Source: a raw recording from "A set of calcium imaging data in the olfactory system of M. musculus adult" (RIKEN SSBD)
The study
The authors use in vivo two-photon GCaMP imaging in adult mice to record sensory neurons, their axon terminals in olfactory bulb glomeruli, and mitral/tufted cells, comparing activity during nasal airflow and during odors at several dilutions.

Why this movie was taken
It is one trial of many, not chosen for its content. The mouse is tracheotomized, with artificial sniffing (one cycle per 0.6 s, inferred). The indicator is GCaMP3 (brighter when calcium rises) in mitral/tufted cells, inferred to be dendrites in glomeruli. The odor is ethyl hexanoate 1:100 (inferred from the file label) for 12 s; onset at about 55 s, so end at about 67 s, is inferred, not recorded. Both panels show the same 453 x 24 µm strip, about 0.66 µm per pixel. Top: fluorescence, lightly smoothed. Bottom: dF/F against the mean of 48-53 s, blurred by 4 µm: black no change, red +30%, yellow +80%, white +150% or more, blue -25%, cyan -50%. Detector offset is not subtracted; motion and bleaching are not corrected. The 272 frames, 0.103 s apart, each average 3 scans and cover 48.0-75.8 s of an 81 s recording. No clock is printed and no structure is labelled.

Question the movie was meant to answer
Does fluorescence in this strip change around the odor exposure, and if so where, when and in which direction?

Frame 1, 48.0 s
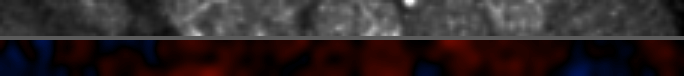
Mitral and tufted cells, the output neurons of the olfactory bulb, are at their pre-odor baseline here, about 7 s before the inferred onset. Each mitral cell, and many tufted cells, sends a primary dendrite into a single glomerulus, where it branches into a tuft and receives glutamate from sensory axons that all express the same odorant receptor. Periglomerular and short-axon cells add inhibition within and between glomeruli, so an odor can excite some tufts while suppressing others.

Resting GCaMP3 fluorescence outlines several rounded, mottled domains tens of micrometres wide, separated by darker gaps. These are probably neighbouring glomeruli filled with dendrites. The compact, very bright body beside one gap may be a labelled soma, but nothing here identifies it.

Calcium is near its reference level: most of the strip sits slightly above the baseline mean, with a few patches slightly below. Artificial sniffing can itself drive activity, because other work shows that many sensory neurons respond to airflow pressure. This weak, widespread elevation could therefore be part of a sniff cycle, but noise, early bleaching or small movement could also produce it, and one frame cannot decide. Ethyl hexanoate will test which glomeruli depart from this state, and in which direction.

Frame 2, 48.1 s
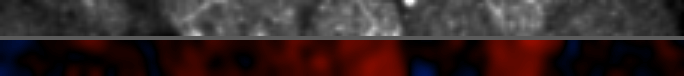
Calcium may be rising in the dendritic tufts of two glomeruli, still about 7 s before the inferred odor onset. Relative fluorescence steps up, to very roughly 10-20% above baseline, in the domain that ends at the gap beside the bright body. It also rises in a second bright domain further along the strip, while the dimmer tissue between them stays near or slightly below baseline.

Both patches roughly follow the outlines of the mottled domains, which favours glomerulus-wide activity over the diffuse elevation noted earlier. Sister mitral and tufted cells share the same sensory input, so their tufts would be expected to brighten together. With no odor expected yet, airflow-driven input from pressure-sensitive sensory axons is a plausible cause, as is spontaneous activity.

One step of 0.1 s is too little to call this a response, and slight tissue movement could also follow domain edges. Sniff-driven calcium should return in these same domains about every six frames.

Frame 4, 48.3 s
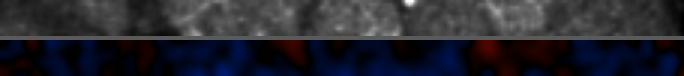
The brief calcium rise in the two glomerular tufts subsides within about 0.2 s, still well before the inferred odor onset. The tuft beside the bright body falls first and furthest, from about 11% above reference to 3% below it. The second falls later, from about 13% to 2%, keeping a weak elevation along one edge.

This fits the falling phase of a sniff-driven cycle, in which sensory input stops, calcium is cleared and glomerular inhibition may help end firing. Dipping below zero need not mean suppression, because the reference averages the pre-odor period and would put any trough below the mean. GCaMP3 is fast enough to follow such a fall: its purified protein releases calcium at about 5 per second at 37 °C, a half-time near 0.13 s (PMC4630588).

Surrounding tissue dips slightly too, which urges caution. The mottled texture stays in place, arguing against a sideways shift, but small focus changes from pulse or breathing, or noise, could contribute. A rise recurring near 48.7 s would support sniff coupling.

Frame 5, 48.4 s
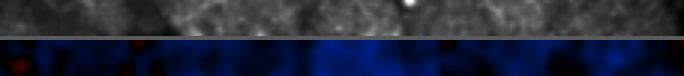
Fluorescence now sits below the pre-odor mean across nearly the whole strip, so calcium may be at a trough in many mitral/tufted dendrites at once. The tuft beside the bright body, which rose earlier, is lowest, very roughly 10-15% below reference, and the second tuft has lost its remaining elevation. A larger swing in the first tuft would fit stronger airflow-driven input to that glomerulus, with calcium clearing between sniffs.

The breadth of the dip weakens the earlier emphasis on two separate glomeruli: the dimmer tissue between domains falls too. Shared sniff timing, or out-of-focus signal from neighbouring dendrites, could explain that, but so could a slight focus shift, which would dim everything together. The mottled texture keeps its place, which argues only against sideways movement. This is also no evidence of suppression, since no odor is expected yet. If the dip is sniff-locked, the same tuft should recover within the next few frames.

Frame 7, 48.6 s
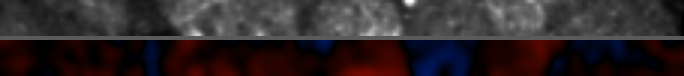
Calcium appears to rise again in the same two glomerular tufts, about half a second after their first rise and close to the 0.6 s sniff period. The tuft beside the bright body stays below reference until 48.5 s, then climbs within one frame from about 6% below to 5% above it, reaching about 12% on the side facing that body. The second tuft rises with it to about 6%, and the large domain on the first tuft's other side to about 4%. The tissue between the two tufts remains about 4% below reference.

This repeat supports sniff-locked input, probably from airflow-sensitive sensory axons driving sister mitral/tufted dendrites together. It also restores some weight to glomerulus-specific activity, which the broad dip had weakened: a uniform focus change would not easily spare the tissue between. Still, two rises cannot establish a rhythm, and such an abrupt step could include pulse- or breathing-related tissue movement. Odor is not yet expected, so this is baseline behaviour.

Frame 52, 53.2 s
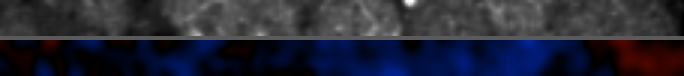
Mitral/tufted dendrites keep a regular airflow rhythm before odor, about 2 s ahead of the inferred onset. The second tuft has peaked eight times since 48.7 s, every 0.60 s, the artificial sniff period, and the first tuft peaks with it. Each swings by about 20% from trough to peak; the large domain swings by about 11% and slightly earlier, so my emphasis on just two glomeruli was too narrow. The latest cycle runs from a low at 52.6 s through a peak near 52.9 s to another low by 53.1-53.2 s. Its falls are within the speed of GCaMP3, and no sideways movement of comparable size follows the rhythm, which leaves sniff-driven sensory input as the best explanation, though focus is not recorded.

Two regions add slower, irregular events. The tissue between the tufts often peaks about 0.1 s after them and reached about 13% at 49.4 s. The far-end domain became more active late, reaching about 12% at 51.7-51.8 s and 14% near 52.9 s; in this last cycle it starts to rise about 0.1 s before its neighbours and part of it stays elevated at 53.2 s. Extra airflow drive or spontaneous bursts in that glomerulus could explain these.

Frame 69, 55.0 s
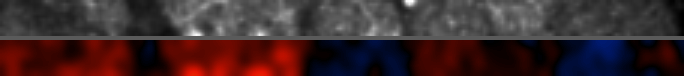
Calcium jumps in the large domain beside the first tuft and in the dim domain beyond it, right around the inferred odor onset. Both sit about 2-3% below reference at 54.9 s, then reach about 16% and 11% above it in one frame, with about 25% or more at the large domain's brightest spots. The gap between them barely changes and the first tuft falls slightly below reference, so a uniform focus change is unlikely. This could be the first ethyl hexanoate-driven input to these glomeruli, but odor delivery and transduction take time, onset is only inferred, and a single frame in the large domain is only modestly above its usual sniff peaks; for the dim domain, which had varied by only a few percent, the step is more unusual. The first tuft's dip resembles earlier troughs, so it is not yet evidence of inhibition.

The preceding sniff is staggered: the far-end domain starts at 54.6 s, most others follow by 54.7 s, and the tissue between the tufts brightens last, by 54.9 s. The late rise of the in-between tissue recurs across baseline, about 0.1 s behind the tufts, so it responds late and is not silent. The far-end domain's early start does not recur reliably: averaged over the baseline sniffs, it rises with the tufts, while the large domain is slightly earlier.

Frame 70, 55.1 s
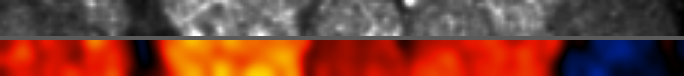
Ethyl hexanoate has probably begun to drive several glomeruli at once. In the large domain, mitral/tufted dendrites climb from about 16% to 55% above reference in one frame, well beyond the sniff swings seen before. The dim domain beyond the gap reaches about 30%, and the second tuft and the tissue between the tufts reach similar levels. The first tuft rises from slightly below reference to about 20% above, so its dip at 55.0 s was transient, not inhibition.

Sensory axons carrying receptors that bind this ester probably release more glutamate onto these tufts, with differing sensitivity, latency and local inhibition grading the response. Movement is now a poor explanation, because the gap hardly changes and the rise stops sharply at the far-end domain.

That domain stays about 7% below reference while its neighbours rise, although in baseline sniffs it rose with them. This argues against an ordinary sniff cycle. Its low calcium could reflect inhibition between glomeruli, reduced sensory input or simply a sniff trough.

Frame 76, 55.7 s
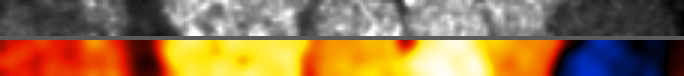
Ethyl hexanoate activity now takes on the sniff rhythm, and each glomerulus follows it differently. Mitral/tufted dendrites in the dim domain fall from about 30% above reference to 7% by 55.5 s, then recover to 37% by 55.7 s, about one 0.6 s cycle later. The large domain peaks near 75% at 55.2-55.3 s, dips to about 45%, and climbs to 94%. The second tuft peaks at 55.3 s, and the first tuft at 55.3-55.4 s, later than the dim and large domains, and is only beginning to recover. Such staggered phases favour glomerulus-specific input over shared movement, and the falls are within the speed of GCaMP3.

The tissue between the tufts becomes the strongest responder, reaching roughly 130% with almost no dip. Its sharp border with the second tuft suggests it is a glomerulus in its own right, not intervening tissue as I had called it. Sustained drive, or calcium summing across sniffs, could explain its build-up.

The far-end domain stays about 10% below reference for the whole cycle, making a simple sniff trough unlikely. Reduced sensory drive is plausible: in other mouse recordings, suppression of mitral/tufted calcium nearly always came with less glutamate input (PMC8059884). Inhibition from neighbouring circuits is the alternative.

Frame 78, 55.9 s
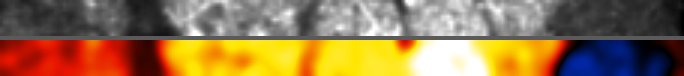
Ethyl hexanoate drive is in its second clear sniff cycle, and the glomeruli keep their staggered order. Mitral/tufted dendrites in the large domain are already past their peak, falling from about 94% at 55.7 s to 76%, and the dim domain tops out near 40% at 55.8 s before easing. The first tuft meanwhile climbs from about 66% to 85%, and the second gains about 15 percentage points by 55.8 s and then begins to ease. This repeats the first tuft's earlier lag, so its delay probably reflects later sensory input or slower local excitation, with shared movement less likely.

The glomerulus between the tufts gains further, averaging near 145% and reaching 150% or more in places, where the display saturates and could hide any peak. Calcium is probably accumulating there because each sniff arrives before the last signal clears.

The far-end domain stays about 10% below reference while its neighbours rise, so its low state now spans more than a sniff cycle. Inhibition and loss of sensory drive both remain unproven; an unsubtracted positive detector offset would understate changes in such dim tissue.

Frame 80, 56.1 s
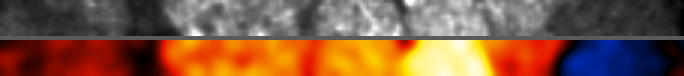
Mitral/tufted dendrites enter the falling phase of their second clear odor sniff, again glomerulus by glomerulus. The large domain drops first, from 76% to about 60% above reference by 56.0 s and then to just over 50%, near its previous trough. The first tuft holds near 80% for that step and falls to about 62% only by 56.1 s, so its lag spans both rise and fall. Delayed sensory input probably contributes. The dim domain roughly halves, to about 15%, and the second tuft falls from about 70% to below 40%.

The glomerulus between the tufts drops out of display saturation to about 125%. Sniff modulation therefore exists there too, contrary to the nearly dip-free build-up I described, but it rides on a large sustained signal.

The far-end domain stays near 10% below reference while its neighbours fall, which weakens shared movement as the cause. Reduced input and inhibition both remain possible.

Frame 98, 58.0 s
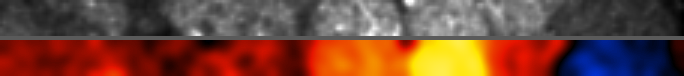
The glomeruli are now diverging in how well they sustain their response to ethyl hexanoate, about 3 s after inferred onset. Mitral/tufted dendrites in the large domain weaken most: sniffs that earlier peaked near 94% and bottomed near 50% now peak near 46% and fall to about 16%. The glomerulus between the tufts stays strongest, but its peak drops from about 145% to 107%. The first tuft still reaches about 78%, while the dim domain peaks near 50%, more than in its first two sniffs.

Bleaching or a uniform focus change would not spare these last two. Receptor adaptation, reduced axonal glutamate release or growing local inhibition could each differ between glomeruli; this recording cannot separate them. In other mice, prolonged odor reduced later glomerular responses mainly through the sensory neurons, because direct stimulation of their axons still worked (PMC4585128).

The stagger persists: the large domain peaks near 57.5 s, the dim domain at 57.5-57.6 s, the second tuft at 57.6 s, the first tuft at 57.7 s and the in-between glomerulus at 57.8 s. The far-end domain remains about 10% below reference throughout, favouring sustained suppression or lost drive over a sniff trough.

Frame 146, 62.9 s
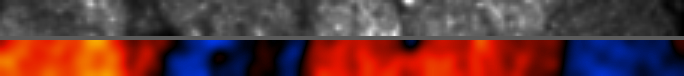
The large domain has switched from excited to below its pre-odor level while ethyl hexanoate is presumably still flowing. Its mitral/tufted dendrites pass through reference near 59 s and now average about 5-10% under it, with the most affected part about 17% under. They retain only about a third of their pre-odor sniff swing, whereas the neighbouring dim domain still swings from roughly 20% to 50%. Odor and airflow therefore still reach the nose, and bleaching or focus drift would not readily reverse one domain alone. Strong drive may have adapted its sensory neurons or pushed them into depolarization block, removing airflow-driven input as well; growing inhibition within the glomerulus is equally possible. A small inner patch stays near reference, so not all of its dendrites are equally affected.

In the dark gap between the dim and large domains, a separate compact structure brightens slowly to about 20% around 59-61 s without the sniff rhythm, and is easing by now. It may be a juxtaglomerular cell integrating local odor input, but nothing identifies it.

The glomerulus between the tufts declines too, its peak falling from about 107% to 61%, while the first tuft still reaches about 64%. The sequence survives: dim domain at 62.4 s, second tuft at 62.4 s, first tuft at 62.5 s, in-between glomerulus at 62.6 s. The far-end domain remains about 10% low.

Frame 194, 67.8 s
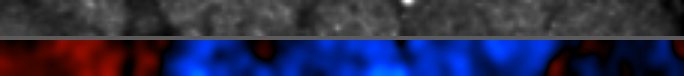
Most glomeruli have lost their ethyl hexanoate response and the far-end domain has recovered, about when odor delivery should end. The last strong sniff peaks in the dim domain at 66.6 s; none of comparable size follows. At 67.2 s the in-between glomerulus was still about 11% above reference, the second tuft 6% and the first tuft 2%. All three then sink to about 17-19% below by 67.8 s, with time constants near 0.3-0.5 s, about what GCaMP3 and calcium clearance would give when drive simply stops. Odor removal ends excitation, but undershoot with little rhythm suggests that airflow input is also weakened, through sensory adaptation, lasting inhibition or mitral/tufted after-hyperpolarization. The large domain, already suppressed at 62.9 s, stays about 12% low, so it may have entered the same state earlier.

The far-end domain holds near 10% below reference until 66.0 s, lifts briefly to 3% below at 66.2 s, then rises to roughly 8% above at 67.3-67.4 s and returns near baseline. Restored airflow drive, or release from odor-evoked inhibition, could explain this. Uniform bleaching could not, particularly as the dim domain also remains about 10% elevated, perhaps from lingering drive.

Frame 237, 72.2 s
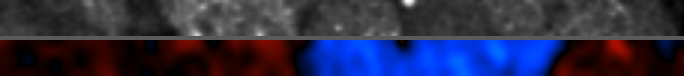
The large domain has regained its airflow rhythm about 5 s after the inferred odor end, while its three neighbours remain suppressed. Its mitral/tufted dendrites averaged about 12% below reference at 67.8 s, with almost no sniff swing. Small swings return from about 70.4 s and grow as the level climbs, and the latest runs from about 4% below reference at 71.7 s to 16% above at 72.0 s before easing. Restored sniff-driven sensory input, or relief from local inhibition, could explain this.

The first tuft, in-between glomerulus and second tuft stay about 20-29% below. Both tufts keep a small sniff swing of about 5-6%, so some airflow drive still reaches them; the in-between glomerulus shows almost none. The bright body among them remains near reference, making focus drift or a blood-vessel shadow less likely. The compact structure in the gap beside the large domain brightens again at about 68-69.5 s and fades by 70.4 s, without a sniff rhythm.

The glomerulus suppressed earliest thus recovers first. Depolarization block or adaptation that began sooner could also clear sooner, but a glomerulus driven hardest might be expected to recover last, so inhibition remains open.

The far-end domain keeps its recovery and cycles again, peaking near 72.1 s at about 9%, together with the second tuft as before odor. The large domain now leads both by about 0.1 s, roughly twice its pre-odor lead, so its own timing has changed.

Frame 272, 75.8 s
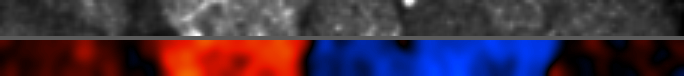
Mitral/tufted dendrites in the large domain have overshot their pre-odor state about 9 s after the inferred odor end. Their sniff peaks have grown from about 20% above reference at 72.6 s to 40% at 73.9 s and 46% at 75.6 s, and the last cycle climbs there from a trough near 23% at 75.3 s before easing. Restored airflow input, suggested at 72.2 s, is therefore not enough, since this domain's pre-odor swing was only about 11% and is now about twice that on a raised level. Ethyl hexanoate clearing slowly from the nasal lining could drive sensory axons newly freed from block or adaptation; rebound from inhibition is the alternative.

The first tuft is starting to recover: its sniff swing has doubled to about 10% since 72 s, with peaks lifting from about 20% below reference to 10% below by 75.7 s. The in-between glomerulus and second tuft stay near 20-25% below, the second tuft still swinging weakly, so suppression outlasts odor by different times in each glomerulus. The far-end domain continues to pulse with airflow, falls from about 15% above reference at 75.1 s and stays near baseline from 75.4 s.

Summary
Mitral/tufted tufts receive odor- and airflow-driven input from sensory axons in each glomerulus, shaped by local inhibition. Before odor (48-55 s), calcium in two tufts and the large domain swung by about 10-20% at the 0.6 s sniff period. From about 55.0 s most glomeruli rose steeply, with repeated peaks in a staggered order: large and dim domains first, then the second tuft, then the first tuft, with the in-between glomerulus last but strongest (about 145%, with parts at 150% or more, by 55.9 s). The far-end domain fell about 10% and lost most of its sniff swing.

Responses then diverged. The large domain weakened by 58.0 s, crossed its pre-odor level near 59 s and stayed about 10% below it. The dim domain kept pulsing until about 67 s, as the kymograph shows, so odor and airflow were still arriving. A separate compact structure in the gap beside the large domain brightened slowly, by about 20% at 59-61 s. By 67.8 s the first tuft, in-between glomerulus and second tuft had dropped to about 17-19% below reference, later reaching 20-29%. The far-end domain recovered by 67.3 s. The large domain's rhythm returned from about 70.4 s, and by 75.8 s its sniffs peaked near 46%, while those three remained low. Adaptation, depolarization block and inhibition are candidate causes that the movie cannot separate.

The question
Yes: fluorescence changes around the odor, clearly in place, time and direction. Five domains increase from 55.0-55.1 s (see 55.7 s), and the far-end domain decreases (55.7 and 58.0 s). The large domain reverses to a decrease near 59 s. After about 67 s three glomeruli stay below reference, while the large domain rebounds (75.8 s). The kymograph's abrupt start and stop, about 12 s apart, support the inferred odor timing, but only for the dim domain it samples. Three other trials of the same odor in this series show the same sequence in the same domains, and sideways movement tied to the sniff is negligible before odor, so chance and motion are poor explanations. Cause is answered only partly: there is no blank-odor control, recorded valve time or focus record. Percentages are approximate because detector offset remains.

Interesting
1. The large domain switches from excitation to suppression during odor, then rebounds. This could mean sensory-neuron block or adaptation followed by slowly clearing odor, or growing inhibition followed by rebound. In other mice, habituation to prolonged odor was mainly peripheral (PMC4585128). I am confident of the sequence, which repeats across four trials, and unsure of the cause. Imaging the sensory axon terminals at several dilutions, and blocking GABA receptors, would test this.

2. The far-end domain stays low during odor and recovers near its end. Loss of sensory drive is plausible, because suppressed mitral/tufted calcium usually accompanies reduced glutamate input in other recordings (PMC8059884); inhibition between glomeruli is the alternative. I am confident of the decrease, which repeats across trials, and bleaching is unlikely because it reverses. Imaging its axon terminals while silencing short-axon or periglomerular cells would distinguish these.

3. Odor spreads the glomeruli apart in time within each sniff. Before odor the two tufts peak together and the large domain leads by about 0.05 s; during odor the first tuft trails the second by about 0.08 s and the large domain leads by about 0.1 s, a lead it keeps after odor. Timing might carry odor information. I am fairly confident, because the shift repeats across four trials, although each lag is near the 0.1 s sampling. Faster imaging with a recorded airflow signal, over several odors, would test it.

